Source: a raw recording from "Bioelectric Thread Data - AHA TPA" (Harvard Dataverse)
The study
The authors seed fibrin threads with human iPSC-derived cardiomyocytes (WTC-GCaMP6f line), plus 5% cardiac fibroblasts in the study's protocol. The threads are meant to carry excitation between pieces of heart tissue. Fabrication conditions compared include cell density, cell purity, maturation medium and long-term electrical stimulation.

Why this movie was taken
It is one of several microscope videos of threads in culture under different conditions. This thread has purified cardiomyocytes, maturation medium and ramped electrical pacing; its age is unknown. "Following3Hz" in the file name may mean during or after 3 Hz pacing; stimulus times are unknown, and a stimulus does not imply a response. Single brightfield view converted to grey, so no calcium signal is shown. Filmed through a microscope with a consumer camera at 29.97 frames/s: 360 frames, 33.4 ms apart, 0-11.98 s, the start of a 23.2 s recording. Shrunk from 1920x1080, with one fixed contrast and gamma 0.7. Scale is unknown and magnification differs between movies. Whole-field shifts may be stage or camera shake. Whether a contraction blocker was used is not recorded for the collection's optical mapping.

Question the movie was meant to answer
The record states none for this file; presumably, does the thread move under this condition, and if so where, how often and how regularly?

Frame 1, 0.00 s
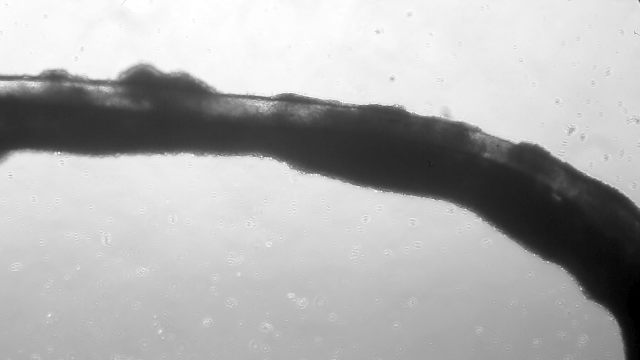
The tissue is a fibrin thread populated by human iPSC-derived cardiomyocytes, built to carry excitation between pieces of heart tissue. In cardiomyocytes generally, an action potential opens L-type calcium channels, the sarcoplasmic reticulum releases more calcium, and myosin pulls on actin until calcium is pumped away again. Gap junctions pass the depolarization from cell to cell, so a well-coupled thread should shorten almost as one at this frame rate, whereas poorly coupled patches would twitch separately. The fibrin bears the load and springs back. Maturation medium and ramped pacing are meant to improve coupling, contractile structure and the ability to follow fast rates; here the test is whether the thread moves, where and how regularly.

The cells appear to have packed most of the thread into a continuous, light-blocking cord, which gives excitation a plausible uninterrupted path. They cover it unevenly: paler windows along the outer side of the bend are probably cell-poor fibrin, bounded by a thin dark rim, and the mounds on that edge are probably cell aggregates. Brightfield absorption cannot distinguish cardiomyocytes from fibroblasts, or living from dead cells deep in the cord. One frame also cannot show whether the thread is contracted, relaxed or quiescent, nor whether pacing is on.

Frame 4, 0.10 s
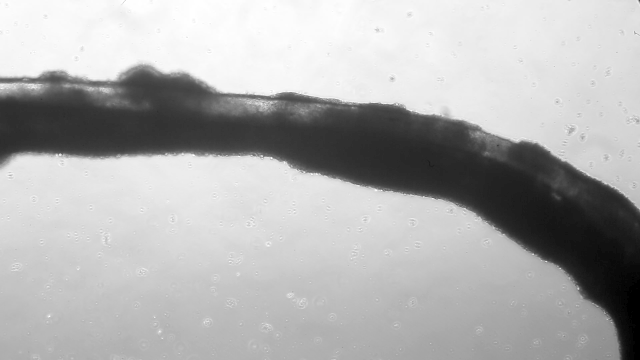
The thread is moving, and it bends as a unit: over this tenth of a second its curve tightens slightly. The descending limb swings toward the inside of the bend, the far straight end sinks the same way, and the outer side of the curve between them lifts very slightly. Particles in the surrounding medium stay put, so stage shake is unlikely.

The simplest explanation is cardiomyocyte shortening in the dense cord. Because the cells appear to crowd the inner side, while the outer side has probable cell-poor fibrin, active shortening against a passive strip would curl the thread inward, much as a bilayer bends. No patch visibly twitches on its own, which fits shared excitation but does not prove it, since a contracting segment can drag quiet tissue along or pull from beyond the field. The motion could also be recoil from an earlier beat. A return stroke and repeats are needed to settle phase, rate and any link to pacing.

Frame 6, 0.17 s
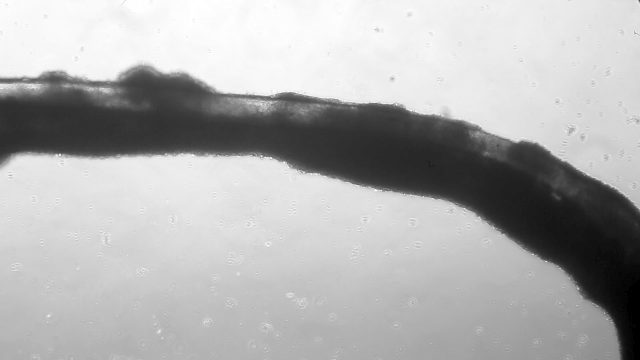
The thread passes through the turning point of its inward bend. The descending limb and the straight end creep a little further to about 0.13 s, and by 0.17 s both have just begun to give ground; these last movements are small beside the stroke before them. The mounds and pale windows keep their form, and no patch twitches separately.

If the earlier curling was active shortening, the cardiomyocytes are probably near the peak of a twitch, where myosin force is balanced by the stretched fibrin and neighbouring tissue. Speed is then close to zero even though calcium and tension may still be high. If it was recoil, the same near-stillness would be diastolic rest, with calcium cleared and the fibrin near its slack shape. The direction of the next full movement should help separate these: straightening would favour a contraction peak, while renewed inward bending would favour rest. At 3 Hz a cycle lasts about 333 ms, so so brief a turn fits within one beat and says nothing yet about rate or capture.

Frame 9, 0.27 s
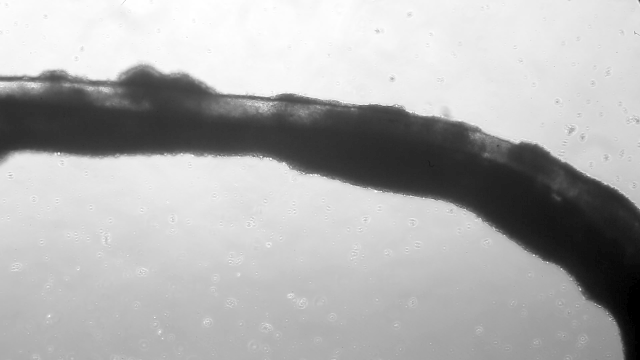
The thread is now straightening, reversing its earlier curl, which favours relaxation after a twitch. The descending limb eases back outward, the far straight end rises and the outer side between them settles slightly, while particles in the medium stay put. The motion builds gradually over the 100 ms, and no patch visibly moves on its own.

In a relaxing cardiomyocyte, SERCA returns calcium to the sarcoplasmic reticulum and Na/Ca exchange expels some; cross-bridges then detach. Here the stretched fibrin would probably supply the recoil, undoing the bend imposed by the cell-rich inner side. The sequence of bend, brief hold and return fits one mechanical cycle shared along the visible thread, although tissue beyond the field could still drive it. The opposite phase is not excluded: axial shortening between anchored ends could also pull a slack bend straighter. Direction alone was therefore a weaker test than I suggested; the longer resting posture between repeats should decide, and rate and pacing capture remain unknown.

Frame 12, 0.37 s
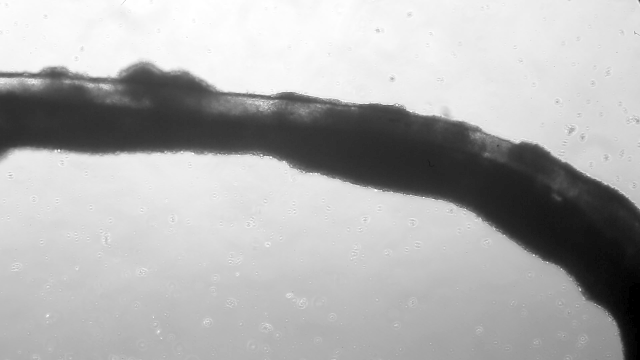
The thread finishes straightening, and its descending limb is already starting the next inward bend while the straight end still rises. The straight end, with its mounds, lifts mainly in the first 33 ms and then slows, reaching its highest at 0.37 s. The limb is furthest outward at 0.30-0.33 s and by 0.37 s has turned inward, with the outer side of the bend lifting alongside it. The two parts therefore do not turn at quite the same moment, and particles in the medium stay put.

If straightening is relaxation, falling calcium has probably let most cross-bridges detach, elastic recoil has carried the straight end up, and the limb's turn marks a new twitch. If straightening is active, the straight end is instead near its contraction peak, so phase remains open.

The limb is now close to where it was just after 0.00 s and moving the same way, so one cycle takes roughly a third of a second. The straight end, however, stands clearly higher than it did then: it may be driven from beyond the field, swing more freely, or not repeat the same movement on each beat.

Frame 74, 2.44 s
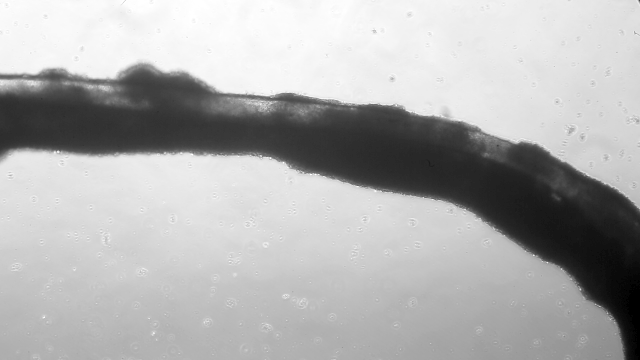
The thread is beating steadily, and large and small movements alternate at its straight end. The straight end reaches a raised posture about every 0.36 s (2.8 Hz), but high peaks near 0.37, 1.07 and 1.77 s alternate with peaks near 0.70, 1.43 and 2.17 s from which the fall is about half as far; at 2.44 s it is climbing toward another large one. The same pattern repeats only every 0.71 s. The descending limb swings inward after every rise, further after a large one.

To keep this up, the cardiomyocytes must recover excitability and clear enough calcium within about 0.36 s. Alternation at so short a cycle may be mechanical alternans, in which calcium release or the action potential has not fully recovered before each second beat. Part of the thread answering only every other excitation, or a purely mechanical effect, could look similar.

Unpaced iPSC-derived cardiomyocytes commonly beat far more slowly; in hiPSC-cardiomyocyte tissue rings without a circulating wave the spontaneous rate was about 0.2 Hz, and 2.4 Hz with one such wave [PMC7070090]. Pacing or re-entry therefore explains this rate more easily than ordinary automaticity. Mounds and paler windows are unchanged.

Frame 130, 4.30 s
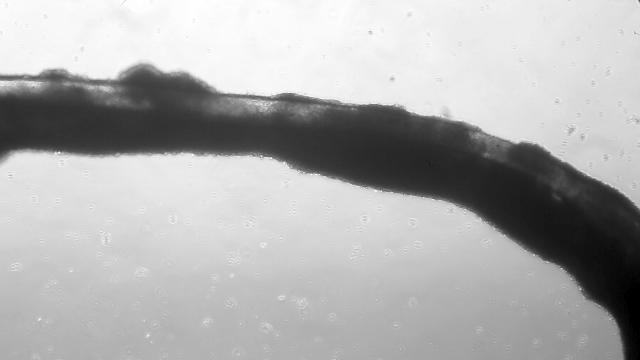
The cardiomyocytes are still driving a beat that is regular in time but alternates in size. The straight end makes a large rise peaking at 3.94 s, is lowest by 4.14 s, and then makes a small rise that has already peaked by 4.27-4.30 s. The spacing is still about 0.36 s, or 2.8 Hz, slightly below 3 Hz.

The descending limb is furthest inward at 4.04 s, about 100 ms before the straight end bottoms out. That lead belongs to the large cycles; after the preceding small rise both parts reach their extremes together, near 3.70 s. A fixed conduction delay would not be expected to switch off on alternate beats, so much of the offset is probably mechanical or reflects locally different twitches.

Landmarks along both edges of the thread draw a few tenths of a percent closer as the limb swings in, and separate again as the straight end rises. This favours inward bending as the shortening stroke, although tilt, or stretch by tissue beyond the field, could do the same. The limb makes a nearly full swing on every beat while the straight end alternates strongly, so any alternans is uneven along the thread. Mounds and pale windows keep their form.

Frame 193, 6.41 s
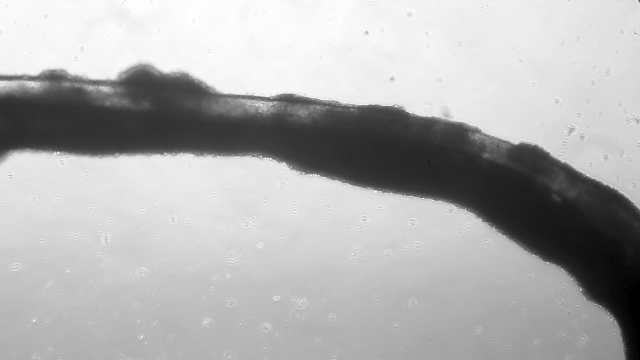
The cardiomyocytes keep up the same two-beat pattern. The straight end makes a large rise peaking at 6.07 s, sinks to its lowest by 6.24-6.31 s and at 6.41 s is near the top of the next, small rise; large and small rises have alternated without a break since 4.30 s. The rate stays near 2.8 Hz.

After the large rise the descending limb is furthest inward at 6.17-6.21 s and back to mid-swing by 6.31 s, so it again turns about 100 ms before the straight end is lowest. After the preceding small rise the two coincide, near 5.87 s. In hiPSC-cardiomyocyte tissues, conduction is usually centimetres per second or faster, about 2 cm/s even in re-entrant tissue rings [PMC7070090]. Unless conduction here is unusually slow, much of the large-cycle offset is probably mechanical, with the straight end swinging late or pulled by tissue outside the field.

The alternation neither grows nor fades, so the thread is in a stable two-beat state and is not visibly tiring. Slower pacing than the nominal 3 Hz, re-entry, or intrinsic beating after pacing all fit the rate.

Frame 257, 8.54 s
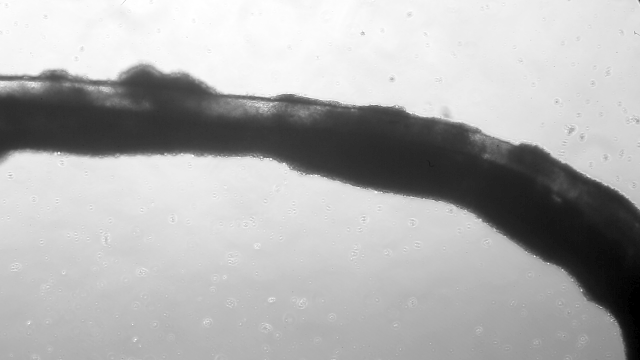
The cardiomyocytes still beat slightly slower than 3 Hz, with large and small movements alternating. The straight end makes a large rise at 8.21-8.24 s, sinks to its lowest near 8.44 s, and by 8.54 s is already close to the top of a small rise. It looks much as it did at 6.41 s, also just short of a small peak; six beats in that gap give 0.36 s each, or 2.8 Hz. A steady 3 Hz rhythm would have drifted by almost half a beat over the same gap.

One-to-one 3 Hz capture is therefore unlikely here. Slower pacing or intrinsic beating after pacing fits better; sustained re-entry remains possible. After this large rise the descending limb again swings furthest inward, at 8.31-8.34 s, about 100 ms before the straight end bottoms out, and by 8.54 s it is fully outward.

The limb completes a full swing while the straight end makes only its small rise, so each small movement accompanies a distinct mechanical beat of the limb. Mounds and windows are unchanged and the swings are as large as before; calcium handling remains unmeasured.

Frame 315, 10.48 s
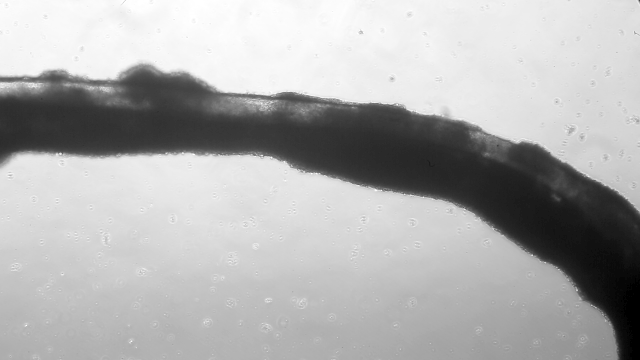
The cardiomyocytes keep beating at a stable 2.8 Hz, large and small movements still alternating at the straight end. After a small rise peaking near 10.01 s it stays low until about 10.24 s, rises steeply between 10.28 and 10.34 s to a large peak at 10.38 s, and is sinking again by 10.44-10.48 s. Exact 3 Hz would drift out of step with this series.

Such regularity probably means one dominant source: a stimulator slightly below its nominal rate, a stable intrinsic focus, or a fixed re-entrant circuit. Timing alone cannot separate these.

The descending limb is furthest inward at 10.48 s, with the straight end still falling after its large rise. At 8.54 s the limb was instead fully outward and the straight end climbing toward a small peak, so the two moments belong to opposite strokes.

The thread's mean posture has also shifted. Since about 4 s the bend and limb have slowly settled toward the inside of the curve, by roughly half of the bend's own beat movement, while the straight end has barely shifted and stationary specks in the medium have not. This may be slow creep of the fibrin, a tonic change in tension, or movement of tissue beyond the field.

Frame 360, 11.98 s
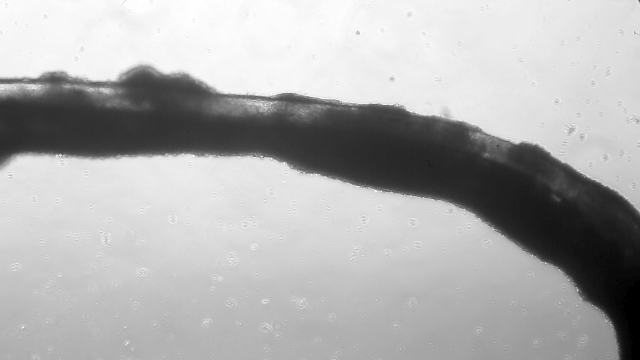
The cardiomyocytes complete another beat at the same pace, with no skipped or extra beat, and the alternation persists. A small rise of the straight end near 11.44 s is followed by a low at about 11.61 s and a large rise peaking at 11.78-11.81 s, with the straight end back at its lowest by 11.98 s. Counting from 2.17 s, the peaks fit 27 cycles of about 0.36 s, near 2.8 Hz, which argues against 3 Hz.

Steady timing means that excitability recovers well enough for every beat, but the unequal rises mean the mechanical response does not repeat from one beat to the next. Incomplete recovery of calcium release in part of the thread is one explanation; the pattern has neither faded nor deepened, so there is no visible fatigue.

Landmarks along the thread still draw together as the limb swings in and separate as the straight end rises, so the inward bend is the likelier contraction. Brightfield cannot show whether the visible segment shortens actively, or whether the limb's earlier turn after large rises is electrical or mechanical. Calcium imaging with recorded stimulus times would separate these.

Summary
Cardiomyocytes packed into the fibrin thread probably shorten together after electrically triggered calcium release, and the loaded fibrin helps restore its shape. The thread repeatedly bends and straightens for all 11.98 s while stationary particles argue against stage motion. The straight end rises every 0.36 s (2.8 Hz), 33 times without a gap.

Large and small rises alternate throughout: large near 0.37, 1.07, 3.94 and 11.78 s, small near 0.70, 4.27 and 6.44 s. The same pattern therefore repeats only every 0.71 s (1.4 Hz). From small peaks the straight end falls about half as far as from large ones. The limb swings inward after every rise with nearly equal strokes (about 10% difference), so the alternation is uneven along the thread.

Landmarks along both edges draw roughly 0.3-0.7% closer as the limb swings inward and separate as the straight end rises. This favours inward bending as the contraction, but tilt or stretch by tissue outside the field could mimic it. Mounds and windows keep their form, but the bend and limb slowly settle toward the inside of the curve from about 4 to 10 s.

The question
Partly answered. The thread clearly moves under this condition: the straight end and the descending limb move most, and the bend between them about a third as far. It makes 2.8 movements per second, regular in timing but alternating in size, through all 12 s.

The movie does not show that the thread follows 3 Hz. The measured rate is slightly lower, no stimulus is marked, and pacing, a spontaneous focus or re-entry could drive it. Three threads of the same collection without recorded stimulation (days 3 and 5) made single slow beats seconds apart, but they may differ in age and medium. Nor can this movie show whether each peak is a separate excitation, or whether the straight end contracts itself or is pulled.

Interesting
1. Large and small movements alternate at the straight end. This could be mechanical alternans, with calcium stores or release channels recovering incompletely, or 2:1 block in part of the thread. Alternans has been induced in hiPSC-cardiomyocyte sheets by isoproterenol and was suppressed when spontaneous beating was slowed [PMC11666346]. One 1.4 Hz beat with two-part motion is less likely, because the limb makes a nearly full swing every 0.36 s. The alternation is certain, its cause is not. Image GCaMP and voltage while stepping the pacing rate: alternans should fade at slower rates.

2. After large rises the descending limb turns about 100 ms before the straight end is lowest; after small rises the two nearly coincide (about 20 ms, less than one frame). A fixed conduction delay does not easily explain this; locally different twitches or mechanical lag may. The timing is clear, the cause unknown. Map calcium activation along the thread, with and without a contraction blocker.

3. The rhythm stays near 2.8 Hz without gaps, perhaps from one stable source. In hiPSC-cardiomyocyte rings one circulating wave gave about 2.4 Hz at day 6 and 3.0 Hz at day 14, against about 0.2 Hz without it [PMC7070090], so re-entry deserves testing, although no closed circuit is visible here. Record stimuli, switch pacing off, and map whether waves spread from a focus or circulate.

